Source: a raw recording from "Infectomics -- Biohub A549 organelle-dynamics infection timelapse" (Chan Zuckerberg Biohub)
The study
Live A549 human lung adenocarcinoma cells carrying fluorescent reporters are imaged in 3D over time on Mantis, a combined label-free and light-sheet microscope, to follow organelle dynamics with and without virus. With this marker the archive holds 30 Zika fields (five wells) and 6 uninfected control fields (one well).

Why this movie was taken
It is one field of that collection, not chosen for what it shows, and may be uneventful. Zika virus was given at MOI 5. Left panel: fluorescence, green = G3BP1 (cytosolic; gathers in stress granules), magenta = pAL17, a viral infection reporter. From general knowledge, not the record, such sensors are anchored in the endoplasmic reticulum and move into the nucleus once cut by the viral protease. Right panel: label-free phase of the same field, one plane. 55 frames, 30 min apart, 3 to 30 h after infection (taking the archive's 'hours post perturbation' as the first frame); 0.227 µm per pixel. Fluorescence is a projection that may not span the whole cell depth, shown with gamma 0.7 and fixed contrast; the brightest parts can saturate. Bleaching, drift and focus are uncorrected.

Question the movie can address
Do the distributions of G3BP1 and the infection reporter, and the cells' shape and number, change over this period, and if so when and in which cells?

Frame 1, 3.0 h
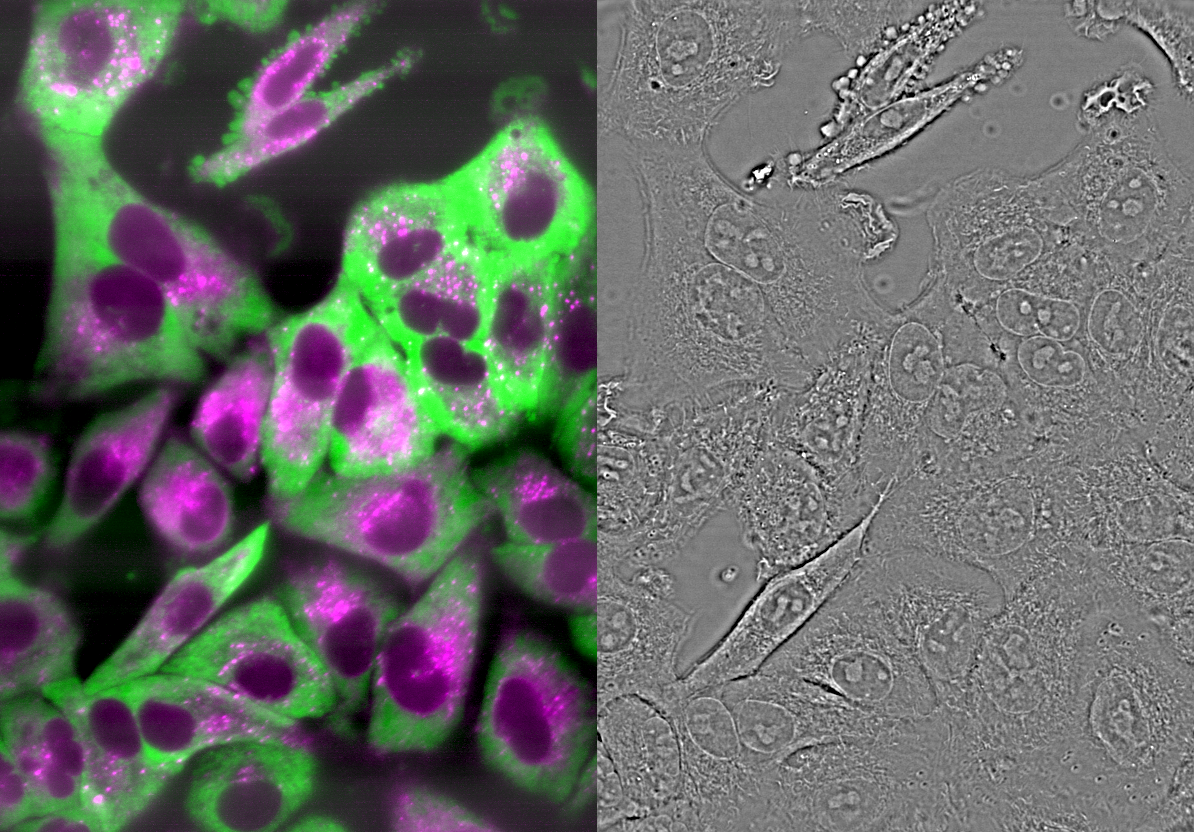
These A549 lung epithelial cells are mostly spread and in contact, and at 3 h they show no clear response to Zika. G3BP1 is an RNA-binding protein that normally stays dispersed in the cytosol. When stress blocks translation initiation, it condenses with stalled mRNAs into stress granules, and work on flaviviruses suggests they often suppress this response. Here G3BP1 is smooth and largely excluded from nuclei, with no convincing granules. Its level differs greatly between neighbours, probably through uneven reporter expression. The small bright spots in the strongest expressers coincide with pAL17 puncta, so I would not call them stress granules.

Zika translates its genome into a polyprotein at the ER, where its protease cuts it. pAL17 should report that activity by moving into the nucleus, but most cells keep it beside the nucleus, in haze and puncta that may be ER, Golgi or lysosomal accumulations. The faint nuclear signal is a baseline, possibly uncut reporter above and below the nucleus or leakage.

Phase shows intact nuclear envelopes and nucleoli. Two narrow, heavily blebbed cells at the edge of the gap already look retracted and carry more nuclear pAL17. That is early for viral killing, so prior stress or poor attachment is likelier. The test is whether nuclear pAL17, granules and cell loss follow, and in which order.

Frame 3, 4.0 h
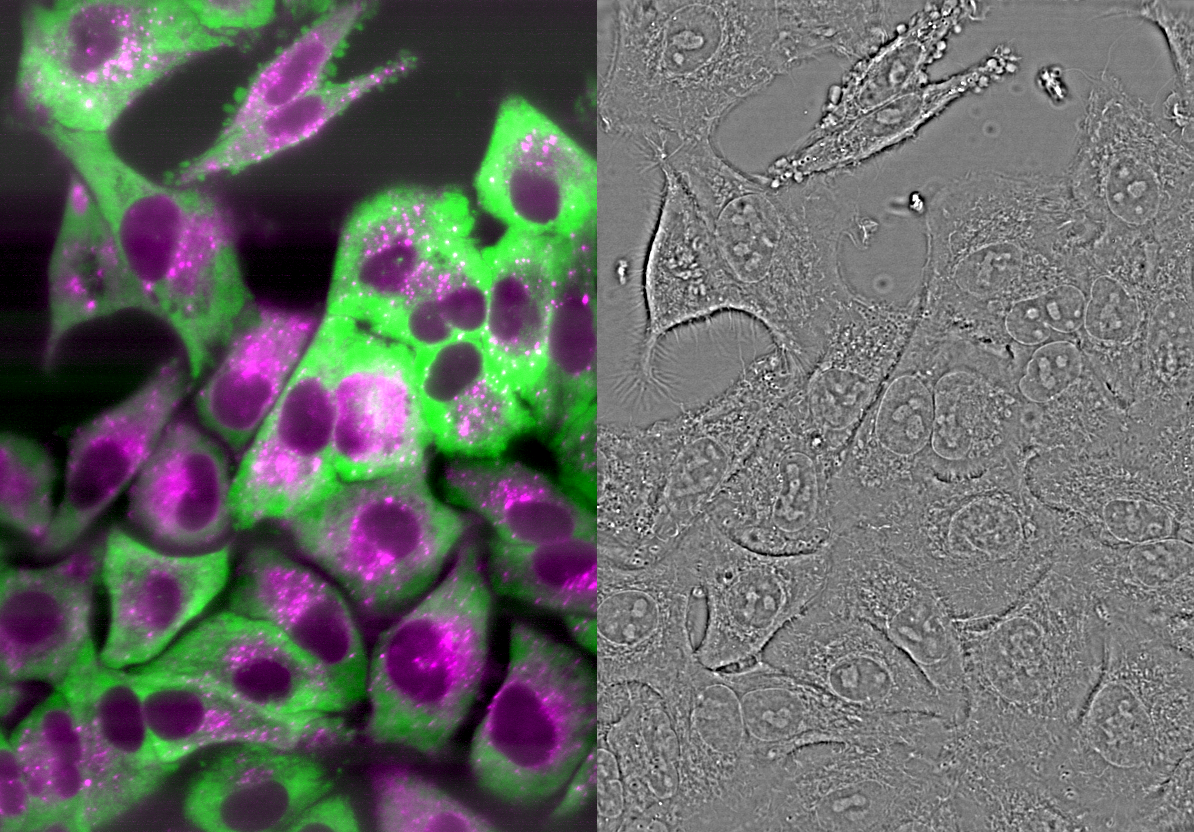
One cell beside the gap has probably entered mitosis, while the population still shows no clear response to Zika. Between 3.5 and 4.0 h this cell, one of a touching pair, pulled in its margins and left fine retraction fibres on the substrate. Its smooth, G3BP1-free nuclear outline disappeared, leaving a small irregular dark patch with pAL17 clumps nearby. That fits nuclear envelope breakdown, with cytosolic G3BP1 flowing around condensed chromosomes and membranes being displaced. Retraction from stress is the alternative; division into two daughters would settle it. Its neighbour keeps an intact nucleus with nucleoli.

Elsewhere the cells are remodelling their adhesions: the narrow cell lower in the sheet respreads steadily into a broad polygon, and a strong G3BP1 expresser partly separates from its neighbours. The two blebbed cells persist with little change, so they are not dying quickly. G3BP1 remains dispersed, and pAL17 stays mostly perinuclear, giving no evidence yet of substantial viral protease activity.

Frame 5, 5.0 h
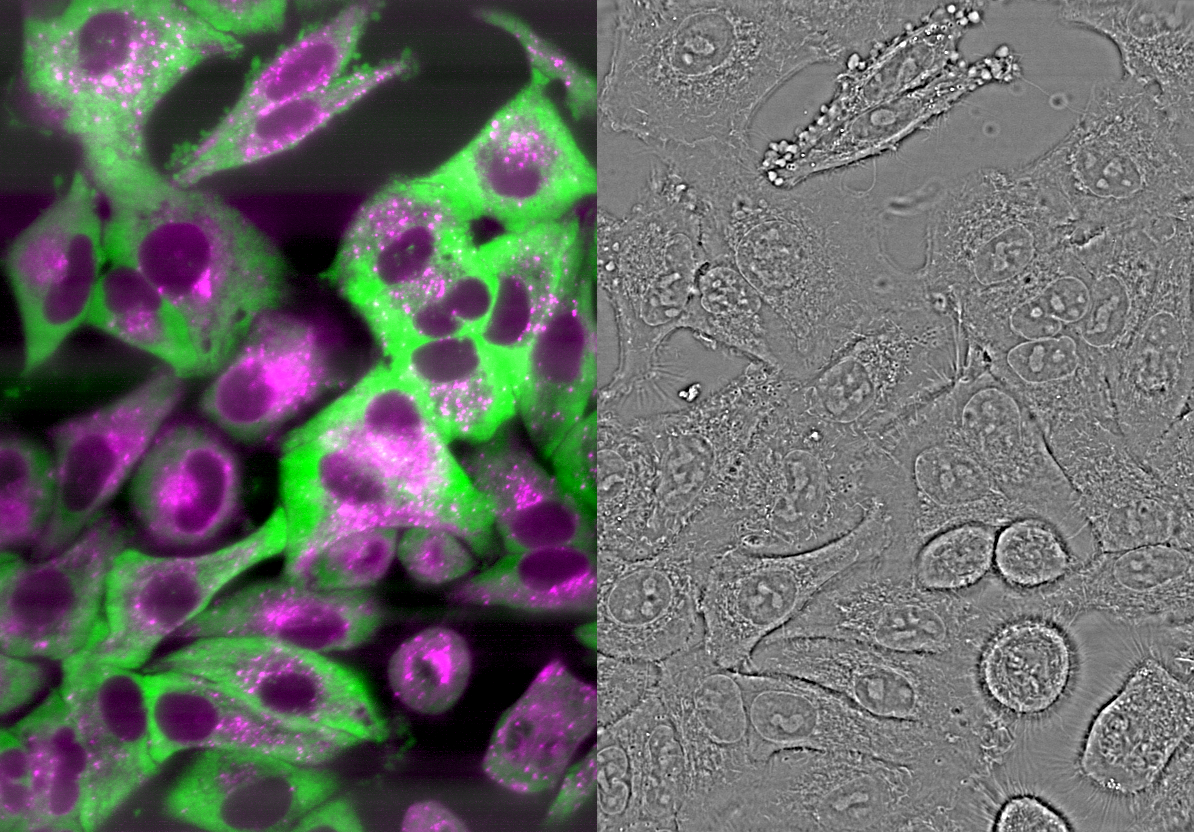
Several cells are dividing, so the rounding here is mitotic rather than an early effect of Zika. The gap-edge cell suspected of entering mitosis has divided: two daughters with newly formed, G3BP1-excluding nuclei now lie beside its neighbour. A second cell in the sheet went from spread at 4.0 h, to round with a central dark patch, probably its chromosomes, ringed by pAL17 clumps at 4.5 h, to two touching daughters at 5.0 h.

A third cell has rounded with a similar dark centre, and another has retracted and lost its nuclear outline. Both have probably entered mitosis, though only division would confirm it. Dispersed pAL17 in such cells cannot be read as protease activity, because nuclear envelope breakdown also mixes the compartments.

In the binucleate-looking strong G3BP1 expresser, haze covering one nucleus now lies between two darker nuclei. Both markers contributed, suggesting overlying cytoplasm rather than cleaved reporter. G3BP1 still forms no convincing granules.

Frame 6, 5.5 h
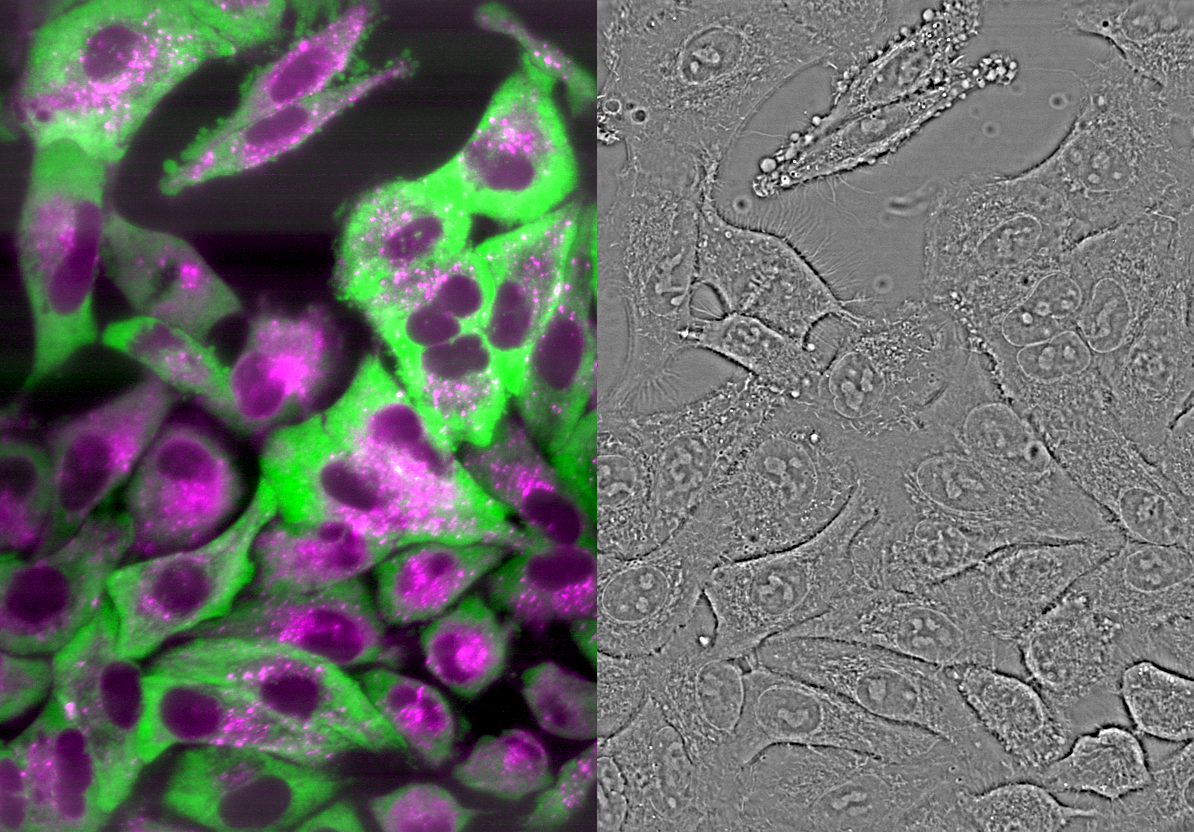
Both suspected mitoses have now probably been completed, so cell number is rising rather than falling after Zika exposure. Where the round cell stood, two adjoining cells lie, each with a G3BP1-excluding nucleus and pAL17 gathered beside it. Anaphase, cytokinesis, envelope reassembly and the start of respreading therefore fit within about 30 minutes. The retracted cell nearby has been replaced by two compact cells, most simply its daughters, though their nuclei are less clear. The pair born by 5.0 h has flattened against the strong G3BP1 expresser, rebuilding adhesions.

The neighbour of the earlier gap-edge division has now pulled in, leaving fans of retraction fibres and losing its smooth nuclear outline around a pAL17 clump. It is probably entering mitosis, but stress retraction remains possible until it divides.

pAL17's return to perinuclear clusters in the new daughters supports mitotic mixing rather than viral cleavage. G3BP1 remains dispersed, and the blebbed pair persists.

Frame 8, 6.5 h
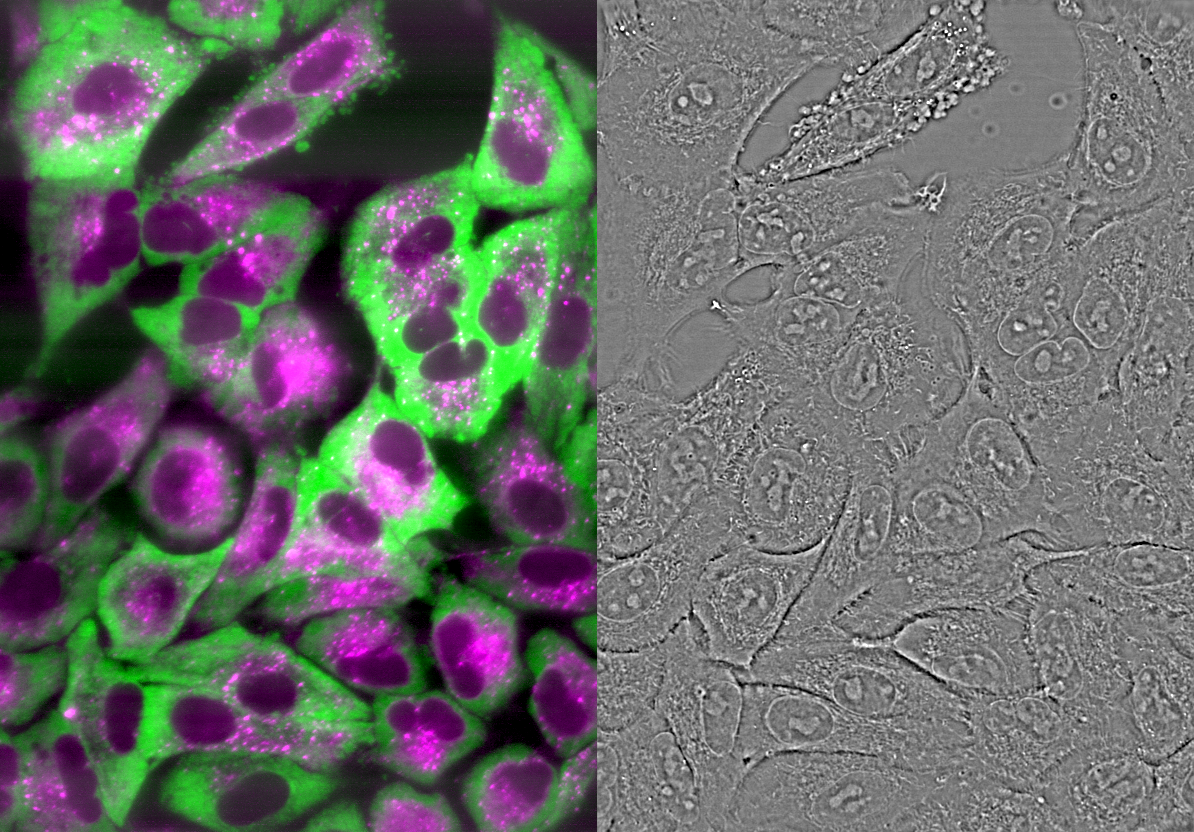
The gap-edge cell was in mitosis, not retracting from stress. By 6.0 h it had split into two separated daughters with blebbing outer margins, probably cortical contractility left over from cytokinesis. By 6.5 h both have flattened into the gap and touch again, with smooth G3BP1-excluding nuclei and pAL17 beside them. The compact pairs lower in the sheet have also respread, showing clear nuclei with nucleoli, which strengthens the case that they were daughters. Cell number is still rising.

The "binucleate-looking" strong G3BP1 expresser may be two overlapping cells: its nuclei now sit in partly separate territories, each with its own pAL17 cluster and a faint seam between them. The blebbed pair now lies pressed together but keeps two nuclei.

In one rounded-looking, low-G3BP1 cell, the nuclear region now holds more pAL17 signal, while phase still shows nucleoli. Viral cleavage is possible, but reporter in overlying cytoplasm is equally plausible, so persistence matters. G3BP1 remains without convincing granules.

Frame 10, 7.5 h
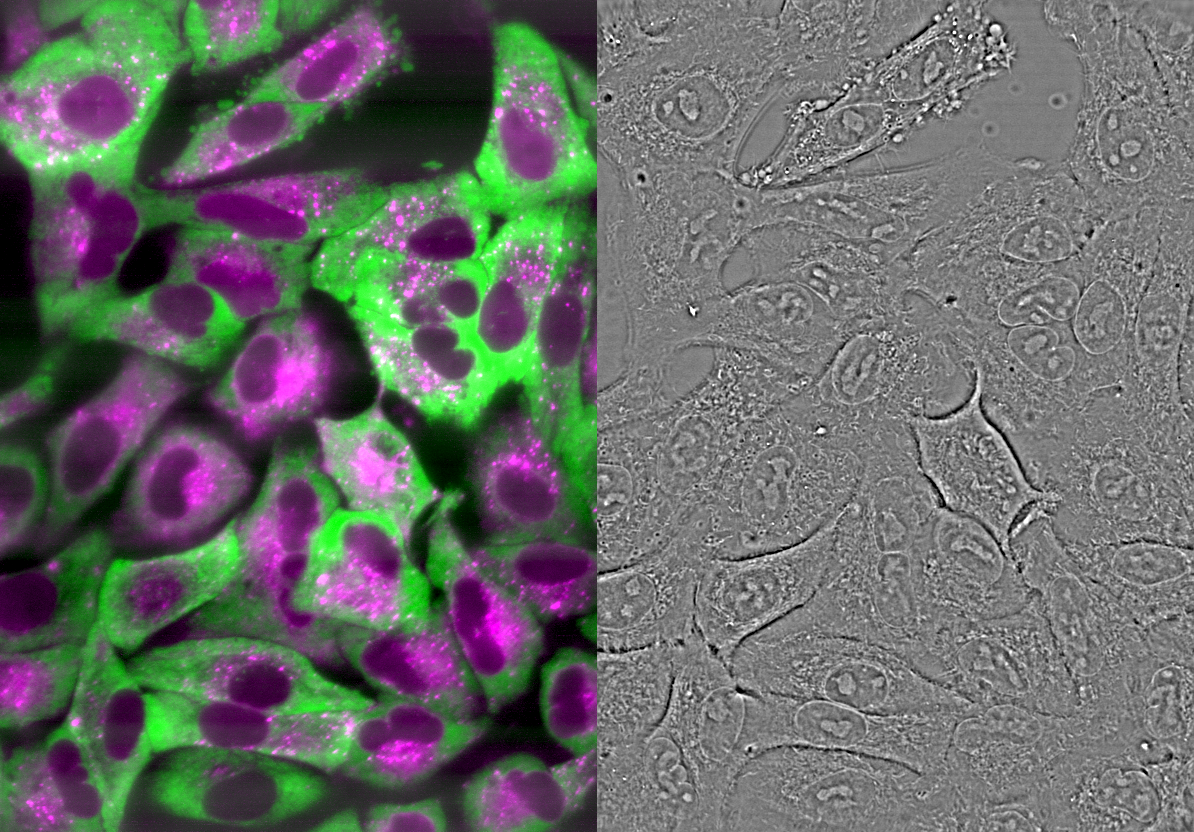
Another strong G3BP1 expresser is probably entering mitosis, so division continues 7.5 h after Zika was added. Through 7.0 h this cell stayed broadly attached, with a smooth, indented, G3BP1-free nucleus. By 7.5 h it has pulled in to concave, phase-dark margins held at anchored corners, and its nuclear outline has gone. pAL17 now fills the cell centre beside a small irregular dark patch, perhaps chromosomes. As in the earlier dividers, this fits envelope breakdown and mixing rather than protease cleavage, though stress retraction remains possible until it divides.

The low-G3BP1 cell flagged for possible nuclear pAL17 now argues against infection: by 7.0 h its nucleus is dark again, with the reporter gathered alongside, so the earlier signal was most likely overlying cytoplasm.

The upper daughter of the gap-edge division is elongating along the gap, nucleus included, as it spreads. The blebbed pair persists; its blebs increased at 7.0 h, then mostly subsided along its sides, suggesting active cortical contractility. G3BP1 still forms no convincing granules.

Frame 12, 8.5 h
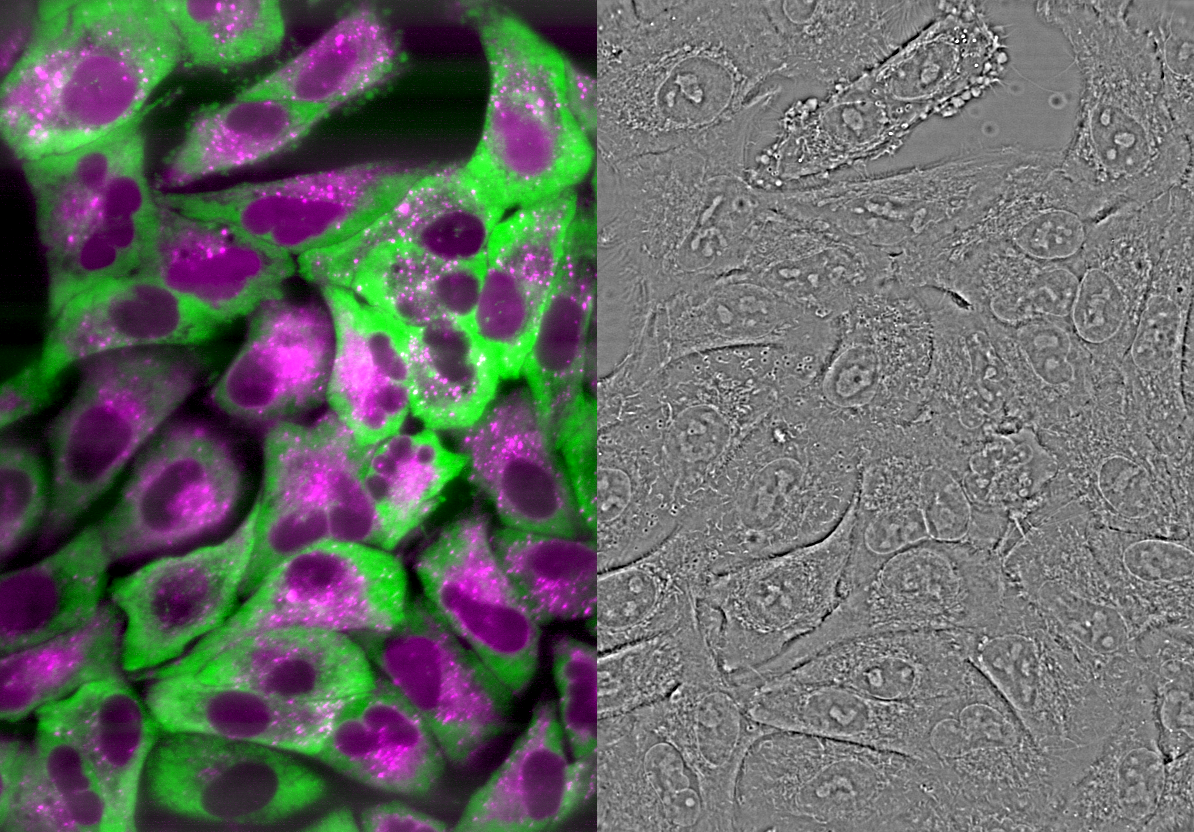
The contracted cell was in mitosis. By 8.0 h it had split into two small rounded daughters, each with an irregular G3BP1-free patch, probably condensed chromosomes, and by 8.5 h both have flattened back into the sheet. Their nuclei re-form unevenly: the upper daughter has a lobed or fragmented nucleus, and the lower one has a cluster of several round, G3BP1-free bodies around a pAL17-rich centre. These are probably separate nuclear lobes or micronuclei, as arise when envelopes close around lagging or scattered chromosomes. A549 cells are aneuploid and prone to this, and uninfected fields of this collection also contain petal-like nuclei, so Zika need not be the cause. Freshly re-forming nuclei can also be briefly lobed, and vacuoles are possible for the smallest bodies.

The first sign of viral protease activity is probably appearing. In several upper cells (the large one at the upper left, the one beside the gap, the elongated gap-edge daughter and the cell below it) pAL17 now fills the nucleus evenly and exceeds the nearby cytoplasm. At 6 h the nucleus of the upper-left cell was still dimmer than its cytoplasm. Elsewhere pAL17 stays perinuclear. G3BP1 remains dispersed, so cleavage has not brought granules with it.

The cell with the stretched, constricted nucleus now shows two nuclear bodies pressed together, so it may be binucleate. Spreading cells have closed the small hole in the sheet near the gap.

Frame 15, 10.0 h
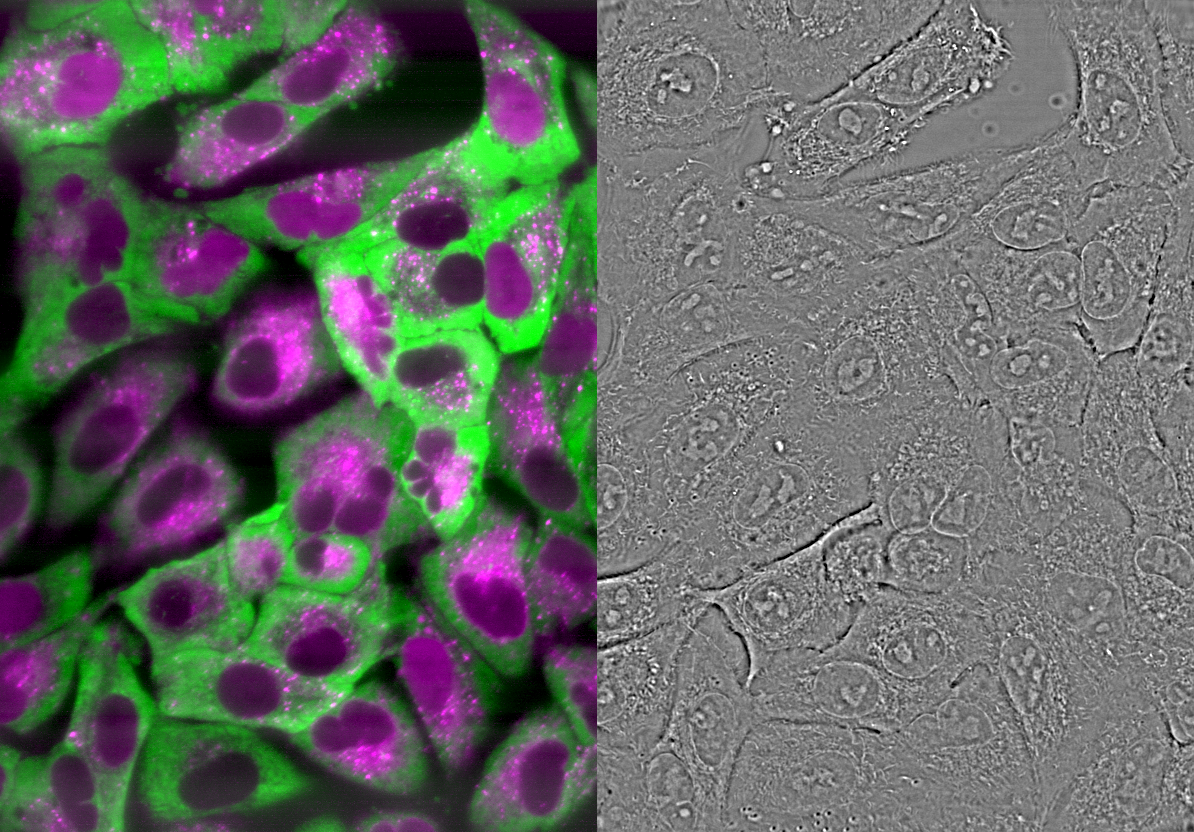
The strong G3BP1 expresser in the lower sheet has divided, so A549 cells are still cycling 10 h after Zika. At 9.0 h it was spread with a smooth nucleus. By 9.5 h it had contracted, its nuclear outline was gone, and pAL17 clumps surrounded an irregular dark patch, probably chromosomes. By 10.0 h two small, closely placed cells lie there; one already has a G3BP1-excluding nucleus beside pAL17, while the other is hazier.

In the upper sheet pAL17 keeps filling the same nuclei. The upper-left nucleus now holds about twice its 4.5 h signal, and the nuclei of the elongated gap-edge daughter and the cell beside the gap stand at least twofold above their surrounding cytoplasm. A steady rise without rounding fits cleavage by viral protease better than overlying cytoplasm or mitotic mixing. The dividing cells keep dark nuclei.

The abnormal nuclei from the earlier division have not resolved after about 2 h. The lower daughter's lobes fan like petals around its pAL17-rich centre, and the upper daughter's nucleus has become more scalloped, weakening the idea of brief re-formation. Chromosome missegregation remains likely, though pulling by the cytoskeleton around the centrosome could also shape the lobes. The nearby cell still has two abutting nuclei, supporting binucleation.

The blebbed pair has lost most blebs along its sides, so it is calming, not dying. G3BP1 stays dispersed.

